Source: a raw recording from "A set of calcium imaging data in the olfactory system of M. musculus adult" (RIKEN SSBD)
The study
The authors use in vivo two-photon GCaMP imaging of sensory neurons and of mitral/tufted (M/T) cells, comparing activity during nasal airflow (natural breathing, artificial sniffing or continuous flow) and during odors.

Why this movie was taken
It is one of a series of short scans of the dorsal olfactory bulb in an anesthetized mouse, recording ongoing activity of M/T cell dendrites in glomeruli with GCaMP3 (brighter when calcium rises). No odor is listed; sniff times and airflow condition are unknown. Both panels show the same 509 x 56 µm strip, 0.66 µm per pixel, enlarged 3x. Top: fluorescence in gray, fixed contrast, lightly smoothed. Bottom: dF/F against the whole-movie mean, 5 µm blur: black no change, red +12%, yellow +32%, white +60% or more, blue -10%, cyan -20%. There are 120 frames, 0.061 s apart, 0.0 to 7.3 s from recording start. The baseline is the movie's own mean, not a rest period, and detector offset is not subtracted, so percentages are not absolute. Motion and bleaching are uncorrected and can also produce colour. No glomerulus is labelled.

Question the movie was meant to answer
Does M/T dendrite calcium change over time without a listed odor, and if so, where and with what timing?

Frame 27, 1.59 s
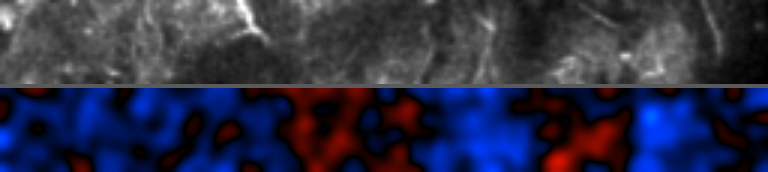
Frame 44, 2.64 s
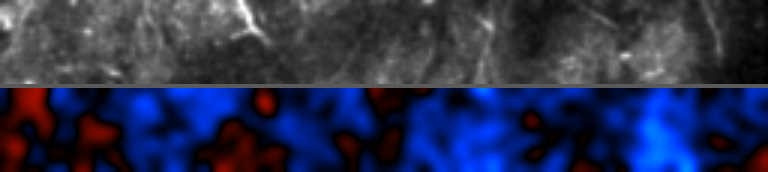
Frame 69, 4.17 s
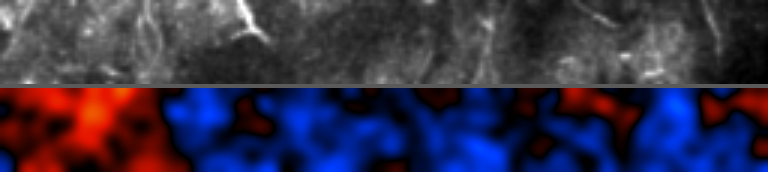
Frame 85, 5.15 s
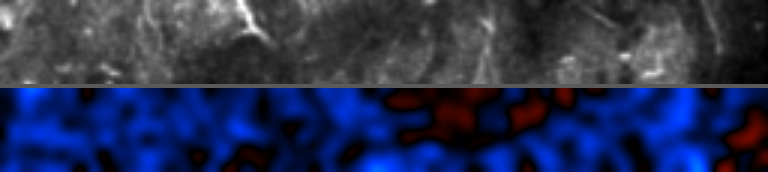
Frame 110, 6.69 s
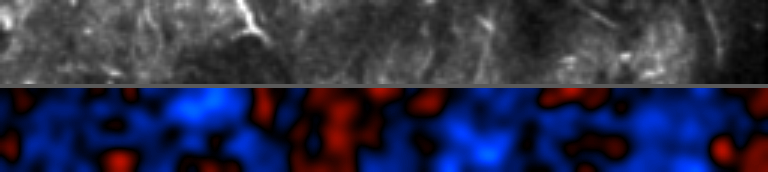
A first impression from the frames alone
A dim territory pulses about a third of a cycle late, often opposite to the patch bordering it. Seen in frames: the dim tissue is low while the bordering patch is raised at 0.37, 1.04 and 1.66 s. It is raised at 1.84, 2.88, 3.31, 4.78, 5.83 and, weakly, 7.30 s, while the patch is near or below its mean. Against the tuft peaks in the notes, each of these six rises comes about 0.12 s later. The frame at 2.45 s is an exception, with both raised. Inference: a late-phase glomerulus, perhaps with more mitral dendrites or stronger feedforward inhibition, may lie against an early one. The notes mention only one of these late rises, at 5.76 s.

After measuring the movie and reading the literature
A dim glomerular region pulses slightly late
A dim area of one mouse's olfactory bulb brightens weakly in a breathing-like rhythm (about 2.7 times a second), after the bright area beside it in 18 of 19 filtered cycles but only 12 of 19 unfiltered ones, and the two areas are not opposite.

Could not be tested: whether the rhythm is breathing (no trace), whether the dim tissue is one glomerulus, and whether mitral dendrites or inhibition cause the delay. Came out against the finding: opposition to the patch, seen in 0 of 19 cycles (3 of 19 after scan-time correction), and a full third-of-a-cycle delay, seen in 4 of 19.

What remains is smaller. The bright tuft beats every 0.361 s, and the patch beside the branching process beats almost with it. The dim tissue below has a weak 2.72 Hz component, 25-fold over background (p=0.0017 against matched autocorrelated noise), where left neuropil and a dark strip have no significant line. It swings 3.1%, against 7.6% for the patch. After band-passing it follows the patch in 18 of 19 cycles, with a mean delay of 0.15 cycle (0.09-0.20), and in 20 of 20 alternative outlines of the territory.

Three measurements weaken this. Without band-passing, the dim peak is later in only 12 of 19 cycles, the same in 2 and earlier in 5. A surrogate that keeps the dim spectrum gives p of about 0.09, though it detects the stronger territories easily. The dark strip near the tuft also carries a 2.9% rhythm by the lenient rotation test, showing that dim areas collect scattered light. That strip follows the tuft's phase, however, and subtracting it leaves a delay of 0.19 cycle. Most listed rises are about one standard deviation, the 7.30 s rise is absent, and slow surges dominate.

Could processing have made it? Image shift predicts about 1% of the variation. Line-scan timing is real, about 38 ms over the strip, but makes lower tissue look early; correction raises the delay to 0.22 cycle, 79 ms. Blur and scatter mix neighbours near the border, where the delay is smallest. The movie-mean baseline and early drift do exaggerate contrast at 0.37 and 1.04 s. Choosing excerpted frames probably produced the impression of opposition.

I judge a real, modestly late rhythmic territory about 70% likely and a distinct glomerulus about 45%. The nearly opposite neighbour is the territory to the right (14 of 19 cycles), not the patch. Of three other movies, all share the rhythm, but one has a coherent step above a third of a cycle, in a region chosen from its phase map.

The nearest opened paper, PMC7378796, already shows odor-free phase differences between tufted and mitral cells. Iwata et al. 2017, the probable source, was unavailable. Only this single local example is added.

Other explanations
1) Border motion, about 2%: predicted SD 0.0006 against 0.0645 observed, and the lag grows away from the border.
2) Line-scan skew, about 2% as the cause: real but of the wrong sign; lower rows are labelled early.
3) Scattered light from neighbours plus slow dim bouts falling late by chance, about 20%. For: surrogate p about 0.09; the dark strip beside the tuft also shows a 2.9% rhythm at the tuft's phase, so dim regions do pick up scatter; 12 of 19 unfiltered peaks. Against: patch (+0.02) and right-hand territory (-0.20) cannot sum to +0.18; subtracting the dark strip gives 0.19. Scatter from an unseen late territory remains possible.
4) Antiphase or lateral inhibition from the patch, about 3%: 0 of 19 cycles opposite (3 of 19 scan-corrected). The territory to the RIGHT is nearly opposite to the dim one (14 of 19 cycles).
5) Hemodynamic pulsation in dim tissue, about 5%: no vessel or second-channel control.

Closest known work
Nearest opened: PMC7378796. Same: odor-free sniff-locking with different phases of tufted and mitral cells by GCaMP6f and patch clamp under anesthesia. Differs: identified cells, inhalation-triggered averages, no adjacent-territory comparison in the passages read. Left as new: only one anecdotal late dim territory beside an earlier one.
PMC6597857 (opened): diverse inhalation-linked M/T latencies, clean-air suppression; mainly odor-evoked.
PMC3610170 (opened): whole-bulb M/T GCaMP2 modulation with respiration in clean air; no territory phases in the passages read.
PMC8059884 (abstract only): diverse inhalation-linked glutamate timing on M/T dendrites.
PMC13116878 (abstract only): glomerulus-specific, partly airflow-driven basal activity; amplitude rather than phase.
Iwata et al. 2017: not opened.

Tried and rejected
Border displacement, with an imposed-shift control recovered. Scan skew as the cause (wrong sign). Single-burst dependence. ROI choice: 20 of 20 variants late. Shared dark-strip signal: subtraction keeps the lag at 0.19. Opposition to the patch. Display clipping: dim gray levels 17-87, none zero; saturated pixels 0.06%, no repeated consecutive frames. My earlier statement that the dark region lacks the rhythm was too strong: it lacks a significant spectral line (p=0.24) but passes the rotation null (p=0.003). The first per-cycle lag list used a search window biased to late lags and is replaced by a check. Checks were software errors. Not runnable: breathing reference, raw 28 Hz data, second channel, cell-type labels.

